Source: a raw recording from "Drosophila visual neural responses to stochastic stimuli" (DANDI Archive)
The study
The authors image neurons of the motion-detection circuit in the optic lobe of living fruit flies by two-photon microscopy during visual stimulation. They alter ion channel expression in single cell types to ask how the timing of inputs to the direction-selective T4 and T5 cells relates to speed tuning. Mi1 is a medulla neuron that excites T4.

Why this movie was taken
It is one of many recordings, from control flies and flies with RNAi in Mi1, collected to measure the response dynamics of individual cell types. This is a female control (Mi1_GC6f) with no manipulation listed. Mi1 neurons express GCaMP6f, which brightens as calcium rises. One grey panel shows fluorescence, excited at 930 nm. The session used visual stimuli, but what was shown during this clip, and when, is not stored. The clip is an excerpt (raw frames 8689-9468 of 11576), with 4 frames averaged into each, lasting 0-59.69 s at about 0.31 s per frame, assuming the file's 13 Hz rate (its series header says 3 Hz, taken to be an error). Averaging hides faster changes. Stored frames appear already motion-corrected, so jumps or black margins may be artefacts; horizontal stripes or uniform flicker are probably stray stimulus light. Contrast is fixed; bleaching is uncorrected. Scale is not recorded; orientation may be rotated or mirrored.

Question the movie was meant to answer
How does calcium in control Mi1 neurons vary over time during a visual stimulus session, and where in the labelled cells?

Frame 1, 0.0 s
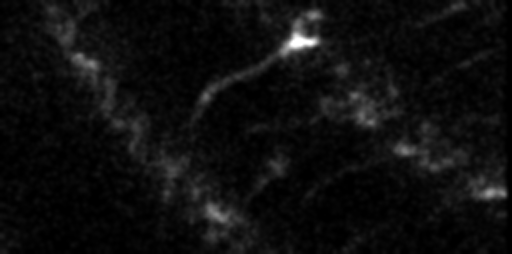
Mi1 neurons repeat across the medulla, one per visual column, each carrying signals from one point in the fly's view. In other work, each Mi1 arborises mainly in layers M1 and M5 and ends in M9/10. Brightening lowers the glutamate Mi1 receives from L1, and glutamate- and GABA-gated chloride channels together shape its ON response [PMC6845231]: Mi1 depolarises, its calcium rises, and it releases acetylcholine onto T4 dendrites in M10 [PMC5435463]. The timing of that input helps set T4's speed tuning, so this control recording probes how Mi1 calcium rises and falls without manipulation.

Here the Mi1 arbors form two layered bands, one nearly continuous and one broken into clumps, linked by thin neurites cut by the optical section. Because further fibres run beyond the clumped band, it is probably M5 and the continuous band M9/10, but orientation is not recorded.

GCaMP6f is dim and uneven along both bands, with a few brighter arbors, consistent with modest calcium in most cells. One neuron stands out: its swollen arbor, beside the clumped band, is far brighter than its neighbours, and its neurite runs toward the continuous band. Higher calcium, stronger expression, a better-centred section or poor cell health could each explain this; one frame cannot separate them, or show whether a stimulus is acting.

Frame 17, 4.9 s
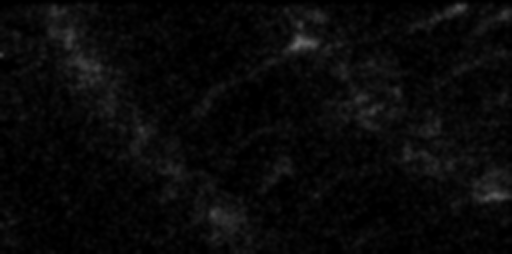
Calcium probably falls and recovers across the Mi1 population in steps rather than as a smooth decline. GCaMP6f roughly halves in both arbor bands between 0.9 and 1.5 s, climbs back over the next 1.5 s to about its earlier level by 3.1 s, then halves again within 0.3 s in nearly every arbor and neurite. Bleaching would not rebound. The shared timing suggests a change over much of the visual field, such as dimming that restores inhibition onto Mi1. Without the stimulus record, that is a guess. The second drop is quicker than GCaMP6f's half-decay of about 0.4 s in fly motor terminals [PMC4846379], so a brief loss of focus may add to it.

The bright neuron's arbor and neurite dim and recover along with their neighbours, so its earlier brightness was not fixed; this weakens the poor-health reading, though stronger expression could still set it apart.

After 3.4 s the cells part. The bright neuron and the M5 arbors keep sinking, while most presumed M9/10 terminals hold or recover slightly and the fibres beyond M5 brighten. Those fibres could belong to cells whose calcium is recovering, but a shift of the plane could do the same, so this last part cannot be assigned to calcium alone.

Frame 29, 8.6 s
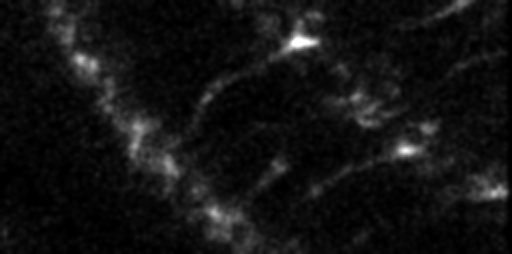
Mi1 calcium probably climbs back in pulses, with different columns joining at different times, and ends in a rise shared across the population. GCaMP6f brightens first in the presumed M9/10 terminals, by 5.5 s, while the M5 clumps stay dim. Most terminals and the bright neuron are higher by 7.4 s, dip at 8.0 s, then rise with most other arbors by 8.6 s, when fine branches stand out in M5. That last step, within 0.6 s and in both layers, fits many columns being excited together, perhaps by brightening.

One terminal clump follows a different course. It peaks at 5.8 s, loses about two-thirds of its signal by 8.3 s while its neighbours climb, then nearly triples at 8.6 s. A swelling on a neurite between the layers, and a thin neurite from the broad M5 clump, fade as it fades. These parts may share a column whose drive fell, so the terminals' early lead says more about which columns were driven than about a difference between layers. A small plane shift could add to the neurite's loss.

A second neuron lights up from 6.8 s, and by 8.6 s its compact M5 arbor and neurite resemble the first cell's. The first is therefore less exceptional than it seemed, again weakening the poor-health reading.

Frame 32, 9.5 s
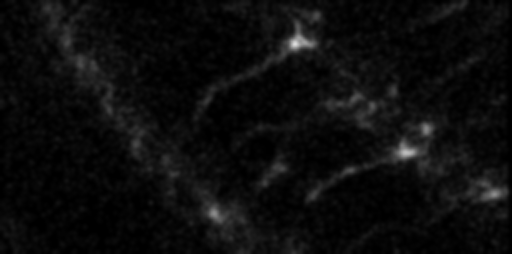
Calcium in most presumed M9/10 terminals probably falls back after a pulse lasting about a second. GCaMP6f holds through 8.9 s, weakens along the whole band by 9.2 s and has lost more than half its signal by 9.5 s. That pace fits calcium clearance plus GCaMP6f decay, whose half-time is about 0.4 s in fly motor terminals [PMC4846379], once excitation drops. The shared fall suggests many columns lost drive together, perhaps through dimming or the end of a stimulus.

The fall is uneven. The broad M5 clump and the second neuron lose only about a quarter from 8.9 s, while the first bright neuron loses over 40%. One terminal clump also falls only about 40%, so slow decline is not confined to M5. Columns losing drive at different times explain this as well as a difference between layers does.

A thin neurite from the broad M5 clump appears by 8.9 s, just as that terminal clump and the swelling between the layers peak, so a calcium rise can explain it without a shift of the plane. The neurites keep nearly the same paths while the terminals fade, although a tilt affecting only part of the band remains possible.

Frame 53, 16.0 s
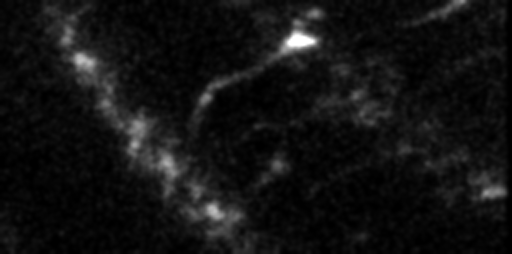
Mi1 calcium probably goes through a deep trough and then two rises, the first shared across columns and the second uneven. GCaMP6f keeps sinking in both layers until 11.7 s. The M5 arbors that seemed to hold their calcium at 9.5 s therefore fell later, which weakens the idea of a lasting difference between layers.

From 12.0 s calcium builds again, most steeply in the terminal clump that outlasted the others and in the swelling between the layers. By 12.9 s the terminals and M5 arbors all brighten together in nearly the same outlines, favouring a calcium rise over a focus change. They lose about half of this by 13.8 s, so the rise is brief, as expected if drive to many Mi1 cells comes and goes together.

The second rise favours other cells. Most terminals climb steeply from 15.4 s and by 16.0 s the first bright neuron flares along its neurite, while most M5 arbors rise modestly and the second neuron stays faint along with its neurite. Columns viewing different points could receive different drive, but that is a guess. An arbor and neurite that stay dim together fit low calcium in that cell, and a fibre beyond M5 that brightens with the terminals may simply share their excitation. A plane shift could still exaggerate the contrast.

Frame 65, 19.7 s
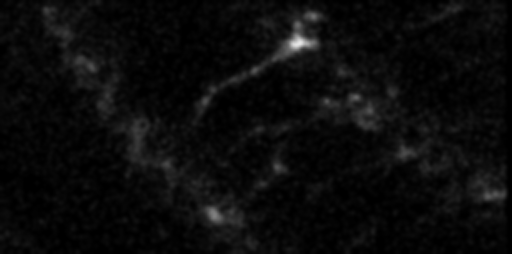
Mi1 calcium probably pulses twice about 2 s apart across many columns, collapses, then rebounds in only some of them. GCaMP6f in the presumed M9/10 terminals climbs to 16.6 s, drops by 17.2 s, recovers from 17.5 s and peaks strongly at 18.5 s, when M5 arbors brighten too. The first bright neuron follows the same dip and recovery. Between 18.5 and 18.8 s the terminals lose over half their signal and both M5 arbors and the first neuron lose a third or more, as if drive to many columns ended together. That is fast even for GCaMP6f, so a brief focus change may contribute.

At 19.1 s one group recovers while most terminals stay low: the terminal clump that earlier outlasted its neighbours, the swelling between the layers, the broad M5 clump and the neurite leaving that clump all brighten again. The compact M5 arbor does so too. This group spans both layers, so it fits renewed drive to particular columns better than a slower M5. M5 is also dim at 17.8 s as most terminals recover, again consistent with columns driven at different times.

By 19.7 s nearly everything has faded. Two adjacent terminal swellings resolve sharply at the peaks, as expected for bright endings of neighbouring columns.

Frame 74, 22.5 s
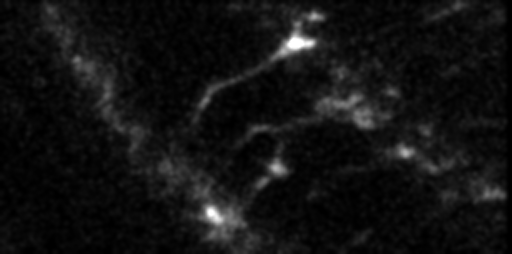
Mi1 calcium probably rises briefly, collapses, then climbs to a peak shared by most neurons but strongest in one linked set of arbors. GCaMP6f brightens in both layers by 20.3 s, falls by about half by 20.9 s, and recovers to its highest level here at 22.5 s. The terminal clump that outlasted the others, the swelling between the layers, the broad M5 clump and the neurite leaving it roughly triple together from 20.9 s. The first bright neuron and the compact M5 arbor also rise about threefold, as expected if excitation returns to many columns.

Most of the presumed M9/10 band rises less and stays well below its 18.5 s peak. Because the strongest responder in that band is a terminal, M5 does not simply lead; the contrast lies between columns. At 22.5 s the neurite from the broad clump can be seen giving off a side branch that carries the swelling and points toward the terminal clump, so these parts probably belong to one Mi1 cell, or to tightly bundled neighbours.

The first neuron loses more than half its signal between 20.6 and 20.9 s, which is fast even for GCaMP6f, so tissue movement may contribute. The later rise looks more like calcium: outlines barely shift, and a fibre beyond M5 brightens with the arbors.

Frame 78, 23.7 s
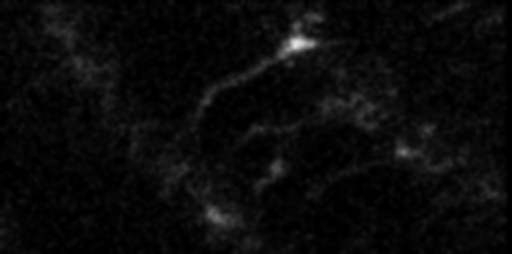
Mi1 calcium probably drains away after the shared peak, over about 1.2 s and in both layers. GCaMP6f in most of the presumed M9/10 band is clearly weaker by 23.1 s. The brightest terminal clump, the broad M5 clump, the neurite between them and the swelling on its branch fall together, losing roughly a quarter to a third by 23.1 s and about 40% more between 23.4 and 23.7 s. Their matched decline supports the idea that they share one cell or column. The widespread fall fits excitation weakening across many columns. Its length suggests that drive tapered or ended at different times, since GCaMP6f usually decays within a few hundred milliseconds once calcium is cleared.

The first bright neuron keeps most of its signal until 23.4 s and dims less than its neighbours. Later drive to its column, slower clearance or stronger expression could explain this.

The last drop is probably mostly calcium, because the thin M5 neurites dim along with their arbors rather than against them. A fine process does become visible beyond the first neuron's arbor at 23.7 s, so a small plane shift could add to the loss.

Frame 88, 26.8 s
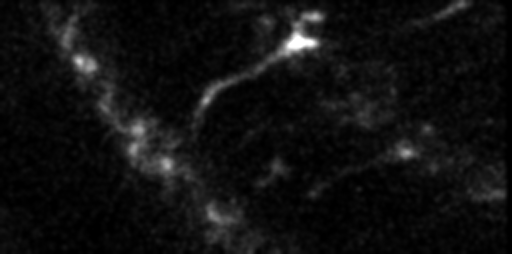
Mi1 calcium probably bottoms out near 24-25 s, then climbs for about 2 s, mostly in the presumed M9/10 terminals. GCaMP6f rises there from 25.2 s and concentrates in separate swellings by 26.8 s, probably the endings of neighbouring columns. GCaMP6f itself can rise much faster, so drive probably ramps up or reaches the columns at different times. The first bright neuron starts earlier, from about 24.3 s, and strengthens along its neurite.

A different set of parts stays behind. The terminal clump that outlasted the others after the last peak fades by 24.6 s and stays low until 26.8 s. The broad M5 clump, its neurite and the swelling on its branch stay low with it, and the clump only regains its 23.7 s level at 26.8 s. These are the parts that rose most at 22.5 s, so the change since then is better read as one column losing drive while others gain it than as a shift between layers. By 26.8 s a compact M5 arbor and its neurite brighten together as well.

A changing plane could contribute, but the near-loss of the broad clump's neurite is expected if calcium is low throughout that cell, and the fibre beyond M5 brightens in step with the terminals.

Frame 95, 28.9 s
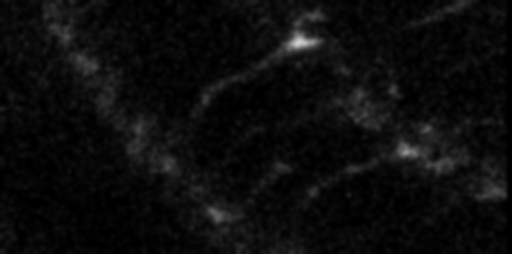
Calcium in the presumed M9/10 terminals probably reaches a peak, then drops quickly as drive to many columns weakens together. GCaMP6f concentrates in the terminal swellings until 27.4-27.7 s, loses about 40% of its signal by 28.0 s and two-thirds by 28.9 s. The swellings fade largely in place and the nearby neurites keep their paths, so a calcium fall explains the main drop better than movement does. The terminal clump near the swelling had responded only weakly; it falls at 28.0 s and then levels off while the others keep sinking.

The layers do not divide cleanly. The compact M5 arbor peaks at 27.7-28.0 s and, with its neurite, outlasts the terminals, whereas the first bright neuron's arbor and neurite decline with them. The broad M5 clump is slightly brighter at the end than at 28.3 s. This favours column-specific timing over a simple difference between layers, especially as the section may not show the M5 arbor and terminal of the same cell.

The broad clump's neurite stays faint throughout, so its slight late gain is small and could reflect focus.

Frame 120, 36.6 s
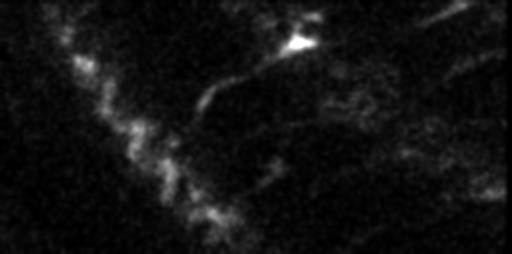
Mi1 calcium probably stays low in most presumed M9/10 terminals for several seconds while other cells remain active, then rebounds strongly in the terminals and the first bright neuron. GCaMP6f in most terminals is already faint at 28.9 s and changes little at first. Over the same period, to about 30.5 s, the compact M5 arbor, its neurite, the arbor at M5's far end and the terminal clump near the swelling all brighten, and the first neuron rises briefly at 29.2-29.8 s. This again fits column-specific timing.

These cells then dim, not all together: the compact arbor keeps much of its signal until 33.5 s and falls only then. Both layers are lowest near 34 s. GCaMP6f decay alone would not take that long, so drive probably stays weak.

Terminals and the first neuron recover by 35.7 s, dip, and are far brighter by 36.6 s, with separate swellings resolved. The return of signal along much of the terminal band fits excitation reaching many columns, perhaps through brightening. The compact M5 arbor does not join in, and its neurite stays faint with it, as expected if that column still lacks drive. Fibres beyond M5 brighten together with the terminals. A plane shift could exaggerate these contrasts, but differing drive to different cells explains them without one.

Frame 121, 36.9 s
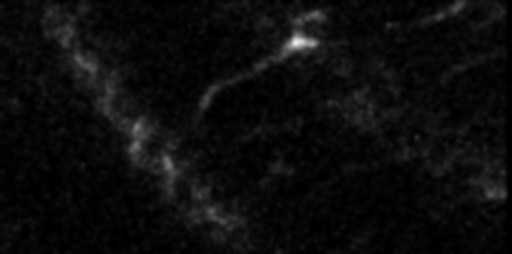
Mi1 calcium probably drops across most of the population within one 0.3 s step, cutting the rebound back without ending it. GCaMP6f falls by about half along the presumed M9/10 band and by a quarter to a half in the M5 arbors, so many columns probably lost drive together, perhaps through dimming or the end of a stimulus. The first bright neuron's arbor dims by over a third and its neurite by almost as much. The terminals and the first neuron still hold at least twice their signal in the trough near 34 s.

Falling calcium may not account for all of it. Halving in 0.3 s is somewhat quicker than the 0.4 s GCaMP6f half-decay measured in fly motor terminals [PMC4846379], and two broad terminal swellings shrink to narrower spots. A small focus change could therefore exaggerate the drop. Even so, arbors, neurites and the fibres beyond M5 all dim in the same direction, which is what a shared loss of drive should produce. The compact M5 arbor, already faint, falls further.

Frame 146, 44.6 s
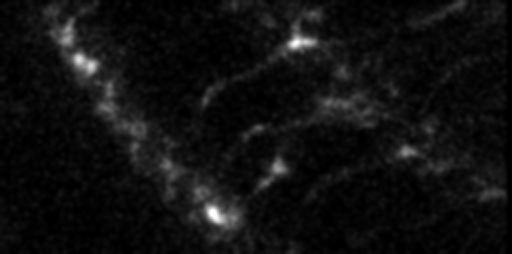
Mi1 calcium probably recovers once more, drains to a deep trough, then surges across both layers. GCaMP6f in the presumed M9/10 terminals and the first bright neuron is higher again from 38.2 s and peaks at 38.5-38.8 s, when the broad M5 clump and the arbor at M5's far end brighten too. Nearly all arbors fall by about half or more by 39.4 s, as if many columns lost drive together. Most terminals then stay low to 43.4 s. The terminal clump near the swelling instead pulses at 40.6 and 42.5 s, as do the swelling and the M5 arbor at the far end, again fitting column-specific drive.

The surge begins in that same clump: by 44.0 s it and the swelling have more than tripled, while the first neuron is only starting to recover. By 44.6 s the other terminals and the compact M5 arbor brighten as well, consistent with excitation spreading to many columns, perhaps through brightening. The terminals respond unequally, strongest toward the two ends of the band. The neurite from the broad M5 clump brightens with the swelling on its branch and with the terminal clump, as expected if they share one cell. Several neurites already showed faintly along similar paths at 43.4 s, so calcium explains this surge better than movement does.

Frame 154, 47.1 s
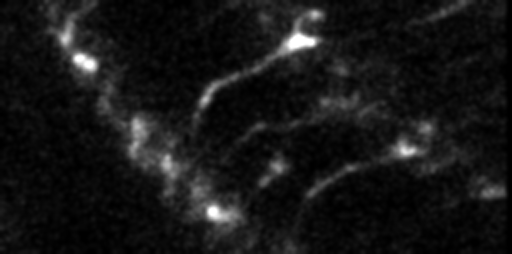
Mi1 calcium probably dips slightly at 44.9 s, then steps up by 45.2 s and stays raised to 47.1 s, longer than most earlier pulses. GCaMP6f decay alone would not hold a signal that long, so drive to these columns probably persists or repeats. In other work Mi1 answers a 5 s flash with a transient and then a plateau [PMC6845231], so steady brightening could also sustain it. The first bright neuron rises in its arbor, side branch and neurite together, as if the whole cell were depolarised. The compact M5 arbor and its neurite strengthen in parallel, and several mid-band terminals rise.

The response is not uniform. The terminal clump that led the surge stays high without rising further, the swelling on the branch between the layers eases from its 44.6 s peak, and the broad M5 clump barely changes, which again suggests column-specific drive.

At 46.8 s the first neuron's neurite can be followed almost to a mid-band terminal, which brightened with its arbor. If they belong to one cell, its M5 and presumed M9/10 compartments rise together. A plane shift might help to reveal that connection, but the neurites gain in step with their arbors, as calcium filling a whole cell should.

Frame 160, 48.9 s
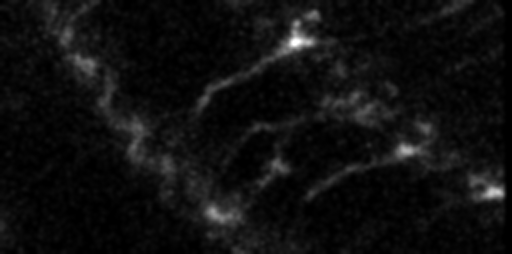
Mi1 calcium probably stays raised until 48.6 s, with a last pulse across both layers, and then falls in most cells. The plateau has therefore lasted more than 3 s, which again suggests sustained or repeated drive. GCaMP6f dips in the presumed M9/10 terminals at 48.3 s. At 48.6 s the first bright neuron, the terminal clump, the swelling, and the M5 arbors brighten together; the broad M5 clump doubles and the arbor at the far end of M5, already rising, reaches its highest level so far.

Between 48.6 and 48.9 s the signal drops throughout, by about half in the terminals and by roughly a third in the first neuron, the compact M5 arbor, the broad clump and the far arbor. The M5 arbors thus follow the same fall. The broad clump and far arbor end above their 48.0 s level only because the last pulse raised them so much. That pulse favoured them over most terminals, which suggests stronger drive to particular columns.

Many columns probably lost drive together at 48.9 s. Halving in 0.3 s is fast for GCaMP6f and the paired terminal swellings blur, so a small focus change may add to the drop, but neurites and arbors dim in the same direction.

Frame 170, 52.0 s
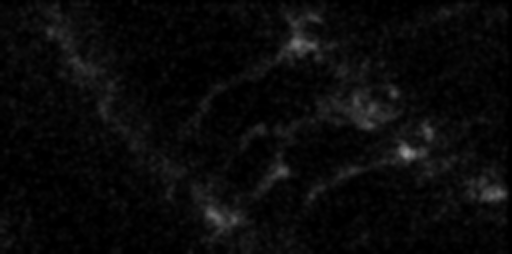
Mi1 calcium probably falls throughout the population, rebuilds slowly in some columns, then makes a brief surge that is gone by 52.0 s. GCaMP6f drops again in both layers by 49.2 s, by a third to a half in nearly every arbor, so the fall that began at 48.9 s is shared rather than split between layers. It is lowest in most terminals from 49.5 s.

At 49.2 s the neurite from the broad M5 clump again shows a side branch bearing the swelling and leading toward the persistent terminal clump. By 50.5 s that clump, the swelling, the broad and compact M5 arbors and the arbor at M5's far end have partly recovered, while most presumed M9/10 terminals stay weak. A terminal recovering with M5 arbors points to the columns being driven, not to a lag of M5.

Between 51.1 and 51.4 s the first bright neuron, the broad and compact M5 arbors and the terminal clump brighten together, with a smaller absolute gain along the rest of the band. This fits excitation returning to many columns, perhaps through brightening. By 52.0 s all have dimmed, the first neuron by almost two-thirds. A small plane shift could exaggerate this last fall, but its shared direction fits loss of drive.

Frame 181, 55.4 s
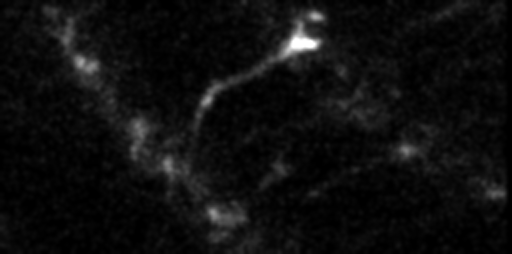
Mi1 calcium probably pulses in both layers, then shifts from one set of columns to another. By 53.2 s GCaMP6f rises in the terminals, the M5 arbors and several neurites together, favouring excitation shared across columns; the broad M5 clump had been building since 52.3 s. It then eases, and the broad clump fades from 54.2 s, even as the first neuron and the paired presumed M9/10 terminals rise. By 54.8 s the persistent terminal clump, the swelling and the broad clump have lost about two-thirds of their signal, along with much of the neurite that links them.

The first neuron rebounds from 55.1 s, and by 55.4 s its arbor and neurite are brightest in this interval and mid-band terminals resolve, while the broad clump and its neurite stay dim. The parts of each presumed cell change together and the two cells move in opposite directions, so different drive to their columns explains the contrast better than a plane shift, which could still exaggerate it.

The first neuron's neurite nearly reaches the mid-band terminals, as at 46.8 s, strengthening the case that they are one cell whose compartments rise together. Around 54.8 s a faint process links its arbor toward a fibre beyond M5, fitting a trunk bound for M1 and supporting the layer assignment.

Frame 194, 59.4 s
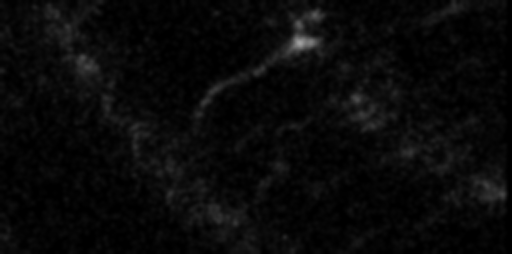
Mi1 calcium probably stays fairly high in most presumed M9/10 terminals and the first bright neuron, surges, then collapses. GCaMP6f in the terminals dips at 56.0 s, rises along the band by 57.2 s and peaks at 58.2-58.5 s, when separate swellings stand out. This fits drive building across many columns. The first neuron stays raised throughout, consistent with sustained or repeated excitation, while the broad and compact M5 arbors, the swelling and the broad clump's neurite stay low.

At 58.5 s the broad and compact M5 arbors and the arbor at M5's far end step up by half or more. The terminal clump peaks in that same frame, and most of the band is at or near its peak. The M5 rise therefore joins the end of the terminals' slower build-up rather than following it, and the terminal clump again behaves like the M5 arbors, which favours a brief pulse to those columns over a lag of one layer. M5 holds at 58.8 s as most terminals start to weaken.

By 59.4 s the terminals have lost about 80% of their peak, and the first neuron and the M5 arbors more than half, the neuron's arbor and neurite dimming along nearly the same path. This fits GCaMP6f decay after widespread loss of drive, perhaps through dimming. The image also moves at 59.4 s, so focus may add to it.

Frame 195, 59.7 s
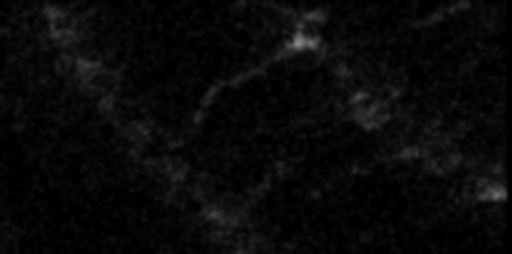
Mi1 calcium probably settles into the trough that followed the last surge, with little further change in most cells. GCaMP6f stays faint along the presumed M9/10 terminals, and the first bright neuron dims slightly more in its arbor and neurite, as expected if widespread drive is still weak and residual calcium is being cleared.

The M5 arbors mostly hold their signal, and the one at M5's far end is brighter by about half. A column driven at a different time could do this, but one 0.3 s step cannot establish a new rise, and a small plane shift could also account for it.

The broad clump's neurite, faint at 59.4 s, is lost against the background while the clump itself keeps its signal; at this level noise or focus could decide whether it shows. The clip therefore ends with calcium low in the terminals and uneven in M5, without showing whether another pulse follows.

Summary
Mi1 neurons carry brightening signals, one visual column each, to T4 dendrites. In other work, glutamatergic and GABAergic inhibition together shape Mi1's ON response [PMC6845231], and Mi1 is probably cholinergic and excites T4 in M10 [PMC5435463]. Here GCaMP6f labels two arbor bands, probably M5 and M9/10, joined by neurites.

Mi1 calcium probably rose and fell repeatedly at irregular intervals. After shared pulses at 0.9 and 3.1 s it sank, then rose across many cells near 8.6-8.9, 12.9, 18.5 and 22.5 s. Most terminals peaked again near 27.5 s, were low until about 35 s and rebounded at 36.6-38.5 s. After another trough at 43.4 s, both layers surged and stayed raised from 45.2 to 48.6 s. Further pulses peaked near 51.4, 53.2, 55.4 and 58.5 s, and the clip ended dim.

Two patterns overlap. Sub-second rises and falls were largely shared by all cells, perhaps from light changes over much of the visual field. Changes over several seconds differed between groups of arbors that cross both layers, suggesting separate drive to different columns.

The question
Partly. Calcium probably varies as shared pulses of under a second to a few seconds, riding on slower rises lasting several seconds that differ between columns. Signal recovered after each trough and the average did not decline, so bleaching does not explain the falls. Two other control flies show the same mix of shared fast and cell-specific slow changes.

Where it varies depends more on the column than on the layer. One terminal clump, the swelling near it, the neurite to the broad M5 clump and, less closely, that clump rose and fell together over seconds (correlations 0.76 to 0.95), whereas the broad clump and the mid-band terminals showed no such relation. A visible side branch joins the neurite to the swelling, so these are probably parts of one Mi1 or of bundled neighbours. The compact M5 arbor and its neurite form a second unit, and the first bright neuron mostly follows the mid-band terminals its neurite approaches. Most mid-band terminals swung widely, about 8- to 10-fold between dim and bright, and the broad M5 clump about 2.6-fold.

Some near-halvings within 0.3 s are quicker than GCaMP6f's usual decay, and small slow image drifts accompany some changes, so focus cannot be excluded. Without stimulus times, scale or a reference channel, the movie cannot give response latency, polarity or tuning.

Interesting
1. Fast changes were shared but slow ones were not. Full-field flicker together with slower patterns moving across columns could do this, as could shared adaptation or a change of focus. Confidence is moderate for the split, low for the cause. Repeating identical stimuli and mapping each receptive field would test it.

2. M5 arbors sometimes seemed to outlast the terminals (9.5, 19.1 and 28.9 s), but a terminal clump outlasted them too, and in the linked group M5 and terminals peaked in the same 0.3 s frame. Different columns are therefore a better explanation than a lag of M5. Confidence is moderate; imaging both compartments of single labelled cells in volume, with a red calcium-independent marker, would test it.

3. The first neuron's arbor, side branch and neurite rose together and stayed high from 45.2 to 48.6 s, suggesting depolarisation throughout the cell. Confidence is moderate for the shared rise, low for the cause. Simultaneous voltage and calcium imaging during light steps could separate sustained drive from slow calcium clearance.

